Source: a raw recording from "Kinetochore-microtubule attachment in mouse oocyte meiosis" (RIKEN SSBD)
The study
The authors ask how the stability of kinetochore-microtubule attachments is regulated in space and time during meiosis I in mouse oocytes, and what part Aurora B/C kinase and phosphatase activity play.

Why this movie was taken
It is one of a set of recordings made to follow Aurora B/C activity with an H2B-tagged FRET sensor. The archive says 500 nM AZD1152, an Aurora kinase inhibitor, was added 1.5 h after nuclear envelope breakdown. The frame of addition is not recorded, and the set may include untreated controls, so treatment of this oocyte is unsure. Left: confocal fluorescence, maximum projection of 5 planes 5 µm apart; green is the donor channel, magenta the acceptor channel, scaled separately, so hue is not a calibrated ratio. Right: transmitted light, middle plane. 47 frames, about 5.03 min apart, 0 to 231.2 min; field 30 µm, 0.119 µm per pixel. The stage at the first frame is not recorded. Whole-field jumps are probably re-centring. Images are smoothed, with fixed contrast and uncorrected bleaching.

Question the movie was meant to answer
Does the Aurora B/C sensor signal on chromatin change over time in the oocyte, and does it respond to AZD1152 if the inhibitor was added?

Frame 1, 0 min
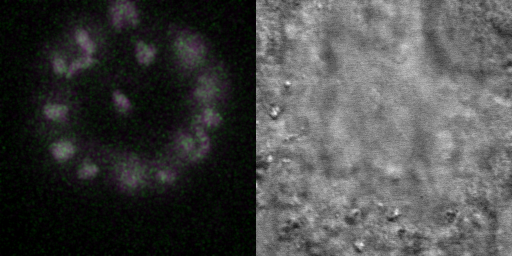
A mouse oocyte enters meiosis I with 20 bivalents, each a pair of homologous chromosomes held together by crossovers and arm cohesion. After nuclear envelope breakdown, microtubules from many acentriolar organizing centres build a spindle and capture the kinetochores. Aurora B/C in the chromosomal passenger complex phosphorylates kinetochore proteins and destabilizes wrong attachments, while phosphatases oppose it and let correct ones persist. The H2B-tagged sensor samples this kinase-phosphatase balance on chromatin generally, not at kinetochores specifically; in the usual design of such sensors, phosphorylation lowers FRET, raising donor relative to acceptor. AZD1152, if added here, should shift the balance toward dephosphorylation.

At this point the chromosomes are condensed, separate bodies, most of them spread around a ring about 20 µm across, with one or two inside it. They occupy a region largely free of cytoplasmic granules, with no distinct nuclear envelope or nucleolus. This fits an oocyte soon after envelope breakdown, its chromosomes still marking the old nuclear periphery, though an early prometaphase belt seen along the spindle axis is possible. No metaphase plate has formed. Donor and acceptor signals both lie on the chromosomes, so the sensor is chromatin-bound, but this single frame gives no activity level.

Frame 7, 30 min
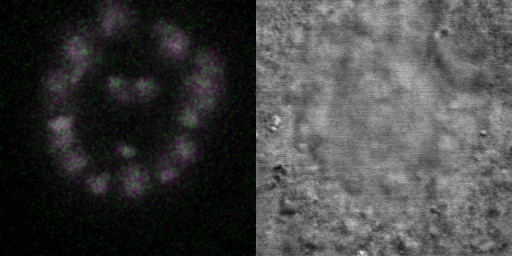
The bivalents stay in prometaphase, held in a ring about 20 µm across that neither collapses nor forms a plate over 30 min. They are not static: neighbours on the ring draw together or separate by a micrometre or more, and two bivalents inside it come to lie side by side, with another just inside the rim by 30 min. These slow, uncoordinated moves probably reflect microtubules and motors acting on arms and kinetochores, though passive drift and focus changes contribute.

The lasting, nearly empty centre shifts my earlier reading toward a prometaphase belt seen along the spindle axis, since chromosomes over a whole spherical shell should also project inside. In other mouse oocytes, this belt forms at the rim of the future spindle equator while the spindle is still round, before it elongates and stretches the bivalents [PMC12457643]. The granule-poor central zone persists, consistent with a spindle region, but microtubules are unlabelled.

Donor and acceptor remain on chromatin, with the donor about 5% lower relative to the acceptor by 30 min than at the start. That direction fits slightly less Aurora B/C phosphorylation, but bleaching or focus could produce so small a change. In a sister oocyte of this set the same ratio falls by about 40% over these 30 min, as an inhibitor should cause, so no response of that size occurs here.

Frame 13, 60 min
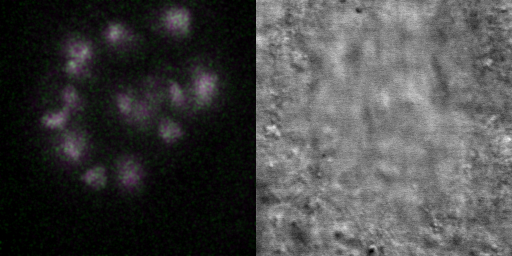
The prometaphase belt is breaking up: bivalents leave one side of the ring and gather inside the spindle region. From about 40 min, two at the lower right rim shift inward, and by 50 min that arc is open. By 55-60 min a loose group runs from the centre to the right rim, while the opposite arc stays in place. Most of this happens between 40 and 55 min, with shifts of a few micrometres relative to neighbours, more directed than the earlier jostling.

In other mouse oocytes, the belt opens and bivalents enter the spindle as it elongates and becomes bipolar, and that is probably happening here. Kinetochore motors and polar ejection forces on the arms would drive it. A tilting spindle could also bring part of the belt inward in projection, and the one-sidedness makes this a real alternative.

No plate has formed, so congression is incomplete. Donor and acceptor show no sustained shift across the bivalents, so there is still no clear change in Aurora B/C activity or inhibitor response.

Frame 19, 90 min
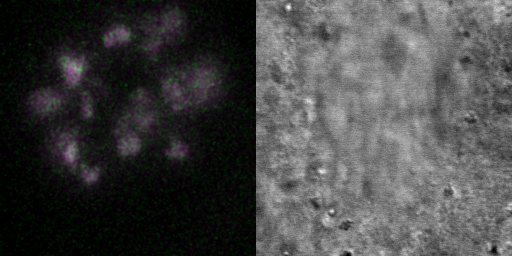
The bivalents are still in prometaphase: they keep entering the spindle region but do not settle at a common equator. On the arc that stayed in place earlier, one narrow bivalent now sits just inside the rim, lying roughly along it. The bivalent at the bottom of the ring stays put until about 75 min, then moves 5 µm or more inward relative to its neighbours by 90 min. The inner group itself spreads and regroups rather than tightening, so the breakup I described at 60 min has not led to steady congression.

Such reversible moves probably reflect lateral sliding and short-lived kinetochore attachments. In other mouse oocytes, stable end-on attachments build up over hours, as rising CDK1 activity and phosphatase recruitment shift the balance. Spindle tilt and depth changes could produce some of this, since several bivalents blur by 90 min.

Donor and acceptor differences on single bivalents do not persist. Averaged over all chromatin, the donor has drifted down to about 9% below its starting level relative to the acceptor, with no step in this interval. The drift fits a slight loss of Aurora B/C phosphorylation, but bleaching could cause it too, and it is not an abrupt AZD1152 response.

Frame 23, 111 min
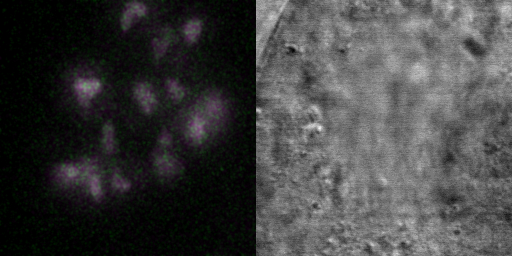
The bivalents are still being pulled in different directions along the prometaphase spindle, and the array lengthens without forming a plate. The uppermost bivalent moves about 4 µm away from the bright one on the left arc, mostly between 90 and 106 min. The outermost bivalent of that arc moves some 5 µm the other way, joining the group at the lower end by 106 min. The width changes little, so spindle elongation is a plausible cause, perhaps with microtubule sliding and kinetochore motors carrying bivalents poleward, but a turning spindle could also stretch the projection. The oocyte's edge first enters the field at 111 min, so the chromosomes now lie nearer the cortex in this plane, through migration or rolling.

The inner group draws together at 95 min, links with the right-hand group at 101 min, then spreads into separate bivalents by 111 min. This supports reversible, mostly unstable attachments.

The belt was already present at the first frame, so filming probably began well after envelope breakdown and AZD1152 addition need not fall here; in a sister oocyte the sensor ratio halved within the first 40 min. Here the donor-to-acceptor balance stays near 9% below its starting level with no step, so no drug response is evident in this interval.

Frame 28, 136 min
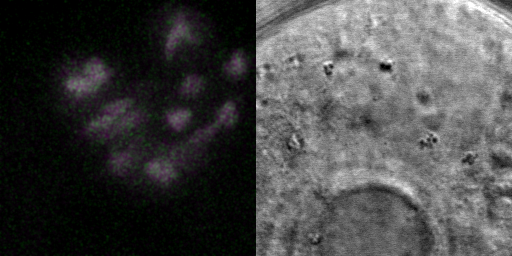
The bivalents still have not biorientated into a plate, and the whole oocyte probably turns or shifts during this interval, carrying the spindle region with it. The cortex that entered the field at 111 min swings around and comes within a few micrometres of the outermost bivalents, while a smooth, rounded body over 10 µm wide comes into focus and passes from beside the spindle region to beneath it. It is probably an oil droplet left from injection rather than a nucleus, since the condensed bivalents lie outside it and the other oocytes of this set contain a similar body. Cortical approach could also include spindle migration, but the cytoplasm changes along with the cortex, so rolling is simpler.

The bivalents merge into blurred groups at 126-131 min, then separate again by 136 min into an open array about 20 µm across. Parallel streaking suggests movement between optical planes, so this clustering is weak evidence for congression. The array has not kept lengthening, which weakens my spindle-elongation reading at 111 min.

Donor and acceptor remain together on chromatin without a sustained relative shift, so neither an Aurora B/C change nor an AZD1152 response is evident.

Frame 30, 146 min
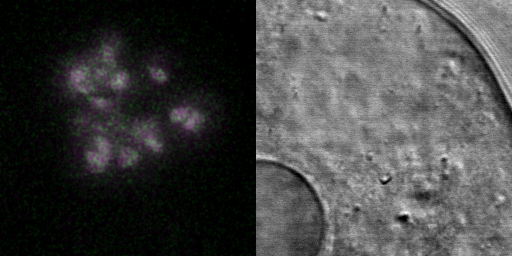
The oocyte keeps turning and takes the bivalents with it. The nearest cortex and the rounded body swing in the same sense around the spindle region by roughly 40°, and the cytoplasmic granules are replaced, so the cell is probably also tilting. The gap between cortex and the nearest bivalents does not close, and may widen to some 5-6 µm, which favours rolling over spindle migration.

The bivalents draw into a tighter array, from about 20 µm to 16 µm across. At 141 min they lie in two loose rows with an open gap between, then regroup by 146 min into clusters on one side, with a pair and a single bivalent apart. There is still no plate. Motors and kinetochore attachments may be pulling them inward, but a new viewing angle could shorten the projection just as well, so this is weak evidence for congression.

Donor and acceptor stay together on chromatin, with only speckle-level differences, giving no sign of an Aurora B/C change or AZD1152 response.

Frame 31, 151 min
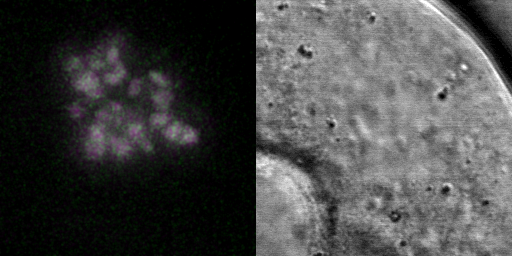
The bivalents remain in prometaphase, loosely grouped with no equatorial plate. The oocyte's in-plane turning has slowed or stopped: the cortex and rounded body keep nearly the same positions, but their edge contrast reverses and different granules come into view. The cell has therefore probably shifted in depth, by rolling or by refocusing.

More bivalents are now resolved. A chain of them links the formerly isolated one to the outermost pair, and the upper and lower groups separate into several bodies. They have probably come into the widely spaced optical planes rather than all moved there within 5 min. The array stays about 16 µm across, so the clusters and gaps I described at 146 min partly reflected which bivalents were in focus. Continued scatter fits attachments that have not yet aligned the bivalents, but does not show that they are unstable.

Donor and acceptor both remain on the chromosomes. Any slight change in their balance is confounded by the depth shift, so no Aurora B/C change or AZD1152 response is evident.

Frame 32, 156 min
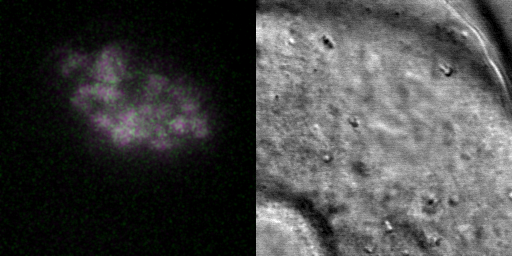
The bivalents are still unaligned, and the oocyte is moving again, so the halt in turning I described at 151 min was at most a pause. The rounded body recedes by about 5 µm while the nearest cortex shifts far less. The cortical edge also changes from smooth to slightly kinked, with a shaded band beneath it. Unequal shifts like these fit rolling or a change in depth better than simple sliding. The kink could be local cortical deformation, but a new optical section explains it as well.

The bivalents now form a blurred, oblique array about 18 µm long and 9-10 µm wide, after a rounder one. The lower group moves inward and closes up with the right-hand chain, leaving a gap along the opposite side. Spindle forces may be gathering them, but a tilted view of the same array could look identical, and this is not a metaphase plate.

The sensor is no dimmer than before: average chromatin brightness rises slightly and the total hardly changes, so the patchy look comes from bivalents crowding and blurring together. Donor and acceptor keep the same balance, showing neither rising Aurora B/C activity nor an AZD1152 response.

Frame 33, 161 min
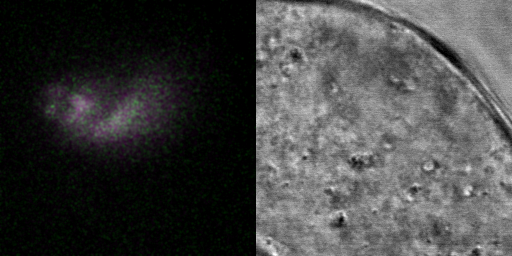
The oocyte is still being displaced, and its bivalents remain an unaligned array now lying partly out of focus. The nearest cortex and the rounded body shift the same way by roughly 4-6 µm, and the chromatin follows by about 3 µm. This is mainly whole-cell movement, and the replaced granules and unequal shifts suggest some rolling or depth change too. The cortex is now smooth, so the kink at 156 min was probably an optical-section effect.

A few bivalents at one end stay partly resolved, while the rest fuse into a hazy oblique band, leaving a notch between them. The spindle region therefore probably tilts in depth, with one end nearer the sampled planes. The array remains roughly 17 µm long, so this blurring is not evidence for plate formation.

Both sensor signals are weaker and diffuse. The donor's relative prominence along the hazy band coincides with defocus, so neither an Aurora B/C change nor an AZD1152 response can be inferred.

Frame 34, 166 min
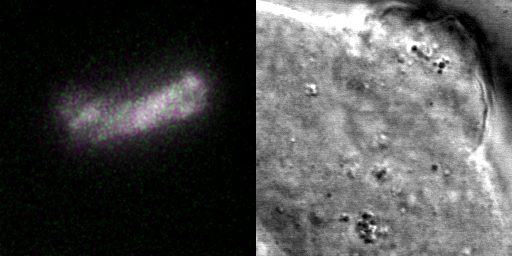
The bivalents are now drawn together in one compact band, about 18 µm long, 5-6 µm wide along most of it, and looser at one end. Chromatin covers some 40% less area than at 156 min and is nearly twice as bright, with total signal only slightly higher, so the bivalents have really packed together. Congression to a metaphase I plate is one reading. The oocyte has also changed orientation, so a ring-like belt turned edge-on is another, and 5 min is not the packing time.

The cortex beside one band end now bulges as a broad lobe with a pinched lower edge, and the band's end lies only about 3 µm from its membrane. The lobe could be a new section or local contraction, but it may be a first attempt at polar body extrusion. Two sister oocytes form similar cortical lobes, one starting at about 161 min with scattered chromosomes and one at 226-231 min, so this timing is not too early. If so, the oocyte is leaving meiosis I and the band may be an anaphase-like mass rather than a plate. No separate homologue sets are visible.

Donor and acceptor overlap, so the dimness at 161 min was largely defocus. The donor is a few per cent higher relative to the acceptor than at 151-161 min, too small to assign to Aurora B/C or AZD1152.

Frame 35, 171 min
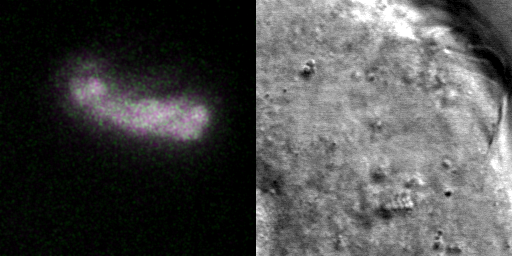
The bivalents hold together as one band while it swings by roughly 30° relative to the nearby cortex. The band stays about 17 µm long and 5-6 µm wide, and its total signal is unchanged, so the chromatin moves as a unit, unlike the independent moves of prometaphase. Its persistence fits a congressed plate, but also a chromatin mass held together while the oocyte tries to divide. At the end that was looser, a small group now curves a few micrometres off the main axis, so packing is incomplete there.

The granules do not show a matching turn, and their pattern changes again. Spindle rotation within the cytoplasm is therefore possible, but rolling combined with tilt could also produce the swing. The cortical lobe is less pronounced and its pinched lower edge is weaker. This fits a changing section, or a polar body attempt that is already being withdrawn; in other mouse oocytes that lack Aurora B and C activity, polar bodies start to form and are then retracted because cytokinesis fails [PMC3937256]. This frame alone cannot distinguish them.

Donor and acceptor remain overlapped along the band, with only speckle-level differences, so no Aurora B/C change or AZD1152 response is evident in the sensor.

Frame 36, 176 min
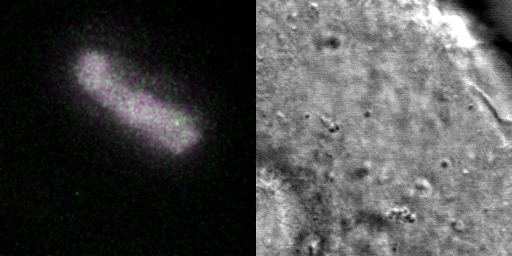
The bivalents now form a straight band. The group that curved off one end at 171 min lies in line with the rest, and the band keeps about the same size, 16-17 µm by 5-6 µm. The last bivalents may have been drawn in by kinetochore motors and spindle forces, although a change in view could also straighten the projection. This fits metaphase I alignment, but without visible kinetochores or spindle it fits equally well a chromatin mass that failed to split. No homologue sets have visibly separated.

The band also swings by roughly 20-25° and now runs nearly parallel to the nearest cortex. If it is a plate, the unlabelled spindle axis points towards that cortex, the orientation used for polar body extrusion in other oocytes. New granules and a changed cortex suggest that rolling or a depth shift contributes. The lobe has given way to a shallow fold or boundary line, so if this was a polar body attempt it is shrinking rather than pinching off; a new section of a cortical wrinkle remains possible.

Donor and acceptor still overlap with only speckle-level differences, showing no clear Aurora B/C change or AZD1152 response.

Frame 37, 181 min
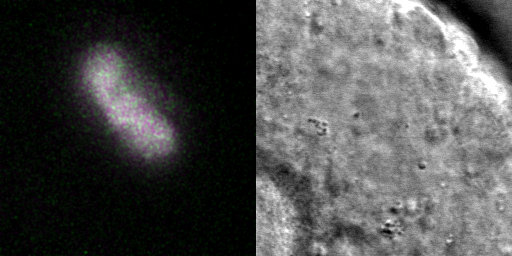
The bivalents hold together as one band while the spindle probably turns within the cytoplasm. The band swings by roughly 15-20° and now lies oblique to the nearest cortex, whose direction barely changes, so the near-parallel alignment at 176 min was transient. Unlike in earlier intervals, several granules near the band can be followed. They shift by about 1 µm, much as the band's centre does, but show little matching rotation. This favours local spindle rotation over whole-oocyte rolling. In other mouse oocytes, cytoplasmic actin and myosin help move the spindle, but neither is labelled here.

The band shortens slightly, to about 14-15 µm, and keeps a similar width and the same total signal, so the chromatin is beginning to pack more tightly along its length. No homologues have visibly separated. The shallow cortical fold is no longer visible, so the cortex bears no polar body in this section. The lobe seen from 166 min has either been retracted or left the section, and a failed attempt at extrusion remains possible.

Donor and acceptor still overlap with only speckle-level differences, giving no clear Aurora B/C change or AZD1152 response.

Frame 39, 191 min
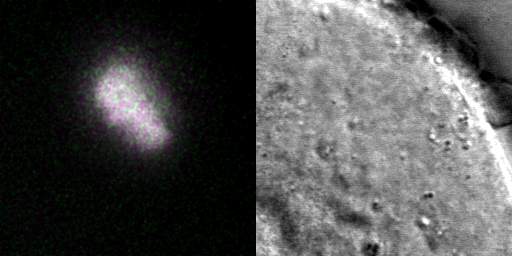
The bivalents are being packed into a shorter, more compact array. It shrinks from about 15 µm to 13 µm by 186 min and 12 µm by 191 min, becoming wedge-shaped, about 6 µm wide at one end and 4 µm at the other. Its area falls by almost a quarter and it brightens, while total signal stays constant, so the chromatin is packing rather than leaving the sampled depth, and tilt alone would not explain this. Balanced kinetochore pulling in a tight metaphase plate could do it, but so could chromatin drawing together as the oocyte leaves meiosis I: a sister oocyte's chromosomes also contract into bright, compact masses after it starts a polar body. Homologues have not visibly separated.

The oocyte also rolls or shifts in depth, because granules are replaced, the rounded body recedes and the cortex turns. The cortex comes some 2-3 µm nearer the narrow end, so this is weak evidence for spindle migration.

The narrow end looks slightly acceptor-weighted. The donor image sits about 0.05 µm off the acceptor image in a constant direction, which tints opposite edges differently, so this shows neither lower Aurora B/C phosphorylation nor an AZD1152 response.

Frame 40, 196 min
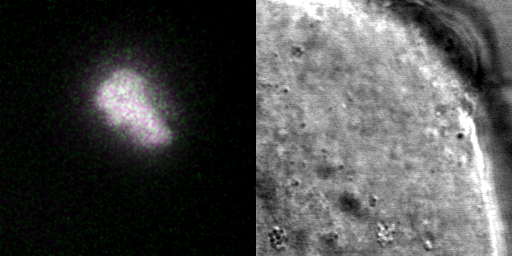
The bivalents hold their compact, wedge-shaped array, now about 11 µm long, so the shortening of 181-191 min has slowed. The wide end draws in by less than 1 µm while the narrow end hardly moves. The shape persists as other parts of the oocyte come into view, its margin is slightly clearer and total signal is unchanged, which supports real packing of the chromatin. Balanced kinetochore pulling near the equator could hold it, but so could chromatin clumping after an abortive exit from meiosis I. Individual bivalents are unresolved, so biorientation cannot be confirmed, and homologues have not visibly separated.

The oocyte probably rolls or shifts in depth, because granules are replaced and the nearest cortex turns by roughly 20° without a matching turn of the chromosomes. The narrow end stays about 5-6 µm from the cortex, so there is no further sign of spindle migration. A kink with a rounded bump under 2 µm wide appears on the cortex; it may be a small bleb, the edge of a cortical fold or a new section, and it is too small to be a polar body.

The narrow end's faint acceptor weighting fits the slight offset between the two channel images, so neither an Aurora B/C change nor an AZD1152 response is evident.

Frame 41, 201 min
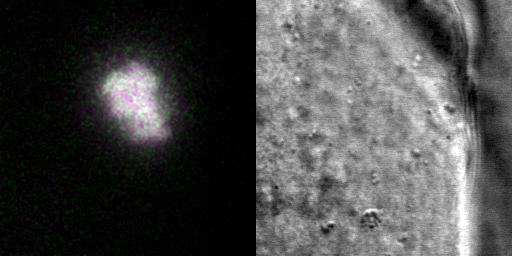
The bivalents stay packed in one mass with homologues not visibly apart. This could be metaphase I, but a chromatin mass left after a failed division would look the same. The array is about 10 µm long, less than 1 µm shorter than before. Its narrow end broadens to nearly 5 µm and a shallow notch appears along one side, so the wedge becomes blunter. A few bivalents may be shifting within the mass, but a turned, uneven plate could look the same.

The array swings by roughly 10-15° and the nearest cortex by about 10° in the same sense, while several granules shift by about 2 µm, so whole-oocyte turning probably explains much of the swing. The gap to the cortex falls only to about 4 µm, still weak evidence for spindle migration. The cortical bump is no longer distinct, which argues against a growing protrusion.

The narrow end loses its faint acceptor weighting, so my earlier hint there carried no biological signal. The slightly stronger donor signal around the margin is also near speckle level, and no AZD1152 response is evident.

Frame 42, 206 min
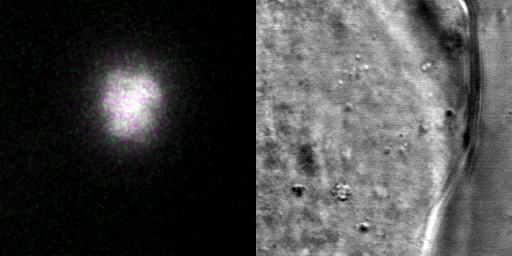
The bivalents draw into a single rounded mass, about 8.5 by 7 µm, and lose the narrow end that made the array elongated. A metaphase plate turning toward a face-on view would look rounder, but a regular disc would keep its 10 µm diameter. The area falls slightly, brightness rises and total signal stays nearly constant, so tighter packing must contribute; loss from the sampled depth is not needed. A plate is no longer distinct, so a metaphase I reading is less secure. Collapse of chromatin after an aborted division fits at least as well. No separated homologue sets are visible, although anaphase seen along the spindle axis could be hidden.

The oocyte turns by roughly 15°: trackable granules swing up to 5-6 µm and the lower cortex tilts in the same sense, while the chromosomes stay near the pivot. The cortex now has a shoulder with overlapping edges, which could be a fold, the out-of-focus remains of a shallow protrusion or a new section. It makes the gap too ambiguous to judge spindle migration.

Donor and acceptor both brighten centrally, fitting denser chromatin there; neither an Aurora B/C change nor an AZD1152 response is evident.

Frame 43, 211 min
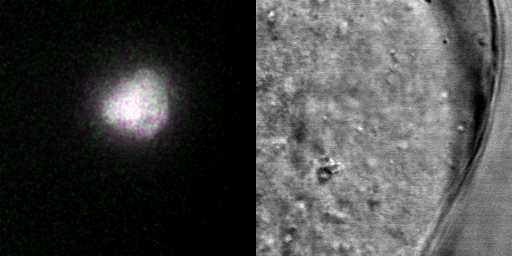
The bivalents remain in one compact mass, but it changes from nearly round to a blunt triangle, with its broad side facing the nearest cortex and its apex toward the cell interior. It stays about 8 µm long and widens from roughly 7 to 8 µm, so the tightening seen up to 206 min has paused. Bivalents may be shifting within a loose metaphase array, but a clump of chromatin turning in depth could look the same. No homologue sets have visibly separated, so this oocyte shows no successful anaphase.

The oocyte rolls or changes depth again: most granules are replaced, and the overlapping cortical shoulder gives way to a smooth curve, which argues against a polar body forming now. The outer edge lies 1-2 µm farther from the chromosomes, but the broad shaded layer inside it leaves the true cortical boundary uncertain, so this shows neither spindle migration nor retreat.

Donor and acceptor still overlap, brightest where chromatin is probably densest. Slight donor weighting on the cortical side fits the small constant offset between the channel images, so there is no clear Aurora B/C change or AZD1152 response.

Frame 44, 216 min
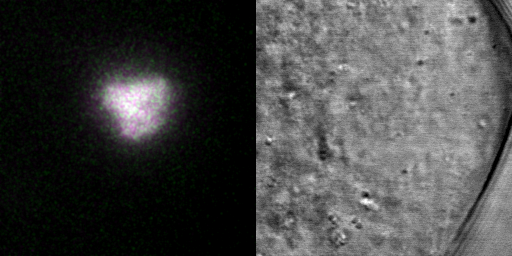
The bivalents remain in one compact mass, apparently turning or rearranging as a unit, with no visible separation of homologues. The blunt triangle stays about 8 µm across, but its broad side now faces along the cortex and one apex points away, roughly a 20-30° turn if its corners correspond. The central peak seen in both channels at 211 min evens out, so the densest chromatin has spread or left the sharpest plane. Spindle rotation could do this, but bivalents shifting within a loose array or an uneven mass tilting would look alike.

Granules are replaced again and the shaded layer under the cortex thins, so the oocyte has probably rolled or shifted in depth. The cortical edge is now clearer and lies about 9-10 µm from the chromosomes, some 2-3 µm farther than before. My earlier hints of migration towards this cortex are therefore weaker, though a different section prevents calling it a retreat.

The donor weighting stays on the cortical side although the chromatin has turned, as expected from a fixed offset between the channel images rather than from a property of those chromosomes. The overall balance shows neither an Aurora B/C change nor an AZD1152 response.

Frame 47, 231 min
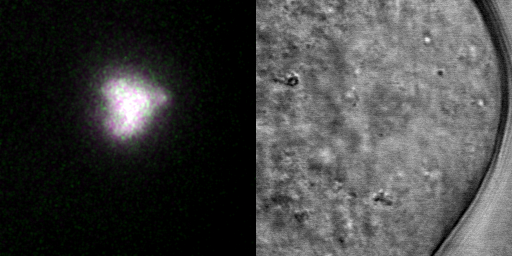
The bivalents remain in one mass at the end of the movie, with no homologue sets visibly separating, and their arrangement is still shifting. From 226 min the corner facing the cortex narrows, and by 231 min it is a tip about 2 µm long that has moved roughly 1 µm relative to the other two corners. This was not a rigid in-plane turn, so one bivalent or a small group is probably being pulled slightly off the rest, or an uneven mass is tilting. Both signals brighten from the centre toward the inner lower corner, fitting denser chromatin there.

The oocyte still rolls or shifts in depth, as the cortical outline and granules change, but the gap to the cortex stays about 9-10 µm, giving no evidence of migration. The smooth cortex bears no polar body. A sister oocyte began a polar body at about 161 min, withdrew it by about 211 min and ended with one two-lobed chromatin mass, so a failed division in this oocyte, around the lobe of 166-176 min, is as plausible as an arrested metaphase.

Donor and acceptor rise together, ending at nearly their starting balance after the small dip of the first two hours. The sensor shows no large Aurora B/C change or AZD1152 response during filming, but without a known addition time it cannot exclude earlier inhibition.

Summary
In mouse meiosis I, an acentriolar spindle must attach each bivalent's homologous kinetochores to opposite poles. Aurora B/C destabilizes attachments and phosphatases oppose it, so bivalents can move repeatedly before they align. Here the bivalents occupied a ring about 20 µm across from 0 to 35 min, probably a prometaphase belt. From 40 min they entered the spindle region on one side, then shifted and regrouped without forming a plate through 111 min. The cortex entered the field at 111 min, and rolling and depth changes complicated the view from then on. By 166 min the bivalents had packed into a band about 18 by 5-6 µm, beside a cortical lobe with a pinched edge that faded by 181 min. The band turned largely as a unit through 181 min, shortened to about 11 µm by 196 min and became a rounded or triangular mass about 8 µm across from 206 to 231 min. Its area nearly halved while total signal changed by only about 10%, so the chromatin truly packed. The band may have been a metaphase I plate, or chromatin in a failed attempt to divide. No homologue separation or completed polar body was visible.

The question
The sensor changed little. Donor relative to acceptor on chromatin fell by about 9% over the first 110 min, without a step, and was back near its starting level by 166-231 min. The fall has the direction of less Aurora B/C phosphorylation, but bleaching, focus and chromatin packing could account for changes this small. In one sister oocyte the same ratio halved within about 40 min and stayed low, as expected for AZD1152, so a response of that size would have been seen here. A second sister showed a similar small dip and recovery, and a third was nearly flat. This oocyte was therefore untreated, or already inhibited before filming, or its sensor had little range left. The belt at the first frame makes addition at about 90 min unlikely. Apparent donor- or acceptor-weighted edges at 191-231 min follow a fixed offset of about 0.05 µm between the channel images and are not biology. Without a confirmed addition time, treatment cannot be decided.

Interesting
1. A cortical lobe appeared and faded (166-176 min), then chromatin contracted to one mass. This may be a polar body attempt that failed. Mouse oocytes lacking Aurora B and C activity begin polar bodies and retract them, resembling ZM447439 or AZD1152 treatment [PMC3937256], and a sister oocyte here did so plainly. I am moderately sure of the packing, less sure of the failed division, since a plate with a passing cortical fold is a real alternative. Labelled spindle, kinetochores and membrane in finer z-stacks, in treated and untreated oocytes, would decide it.

2. The band swung about 15-20° at 176-181 min while trackable granules hardly rotated. The spindle may turn locally, driven by actin or myosin. Confidence is low to moderate. Three-dimensional tracking of the spindle poles and cytoplasm, with and without actin disruption, would test it.

3. Bivalents left the ring on one side first (40-60 min). Spindle assembly or capture may be asymmetric, but tilt is a real alternative, so confidence is low. Imaging microtubule organizing centres and kinetochores in three dimensions from envelope breakdown would show whether the first-entering side has more microtubules or earlier attachments.

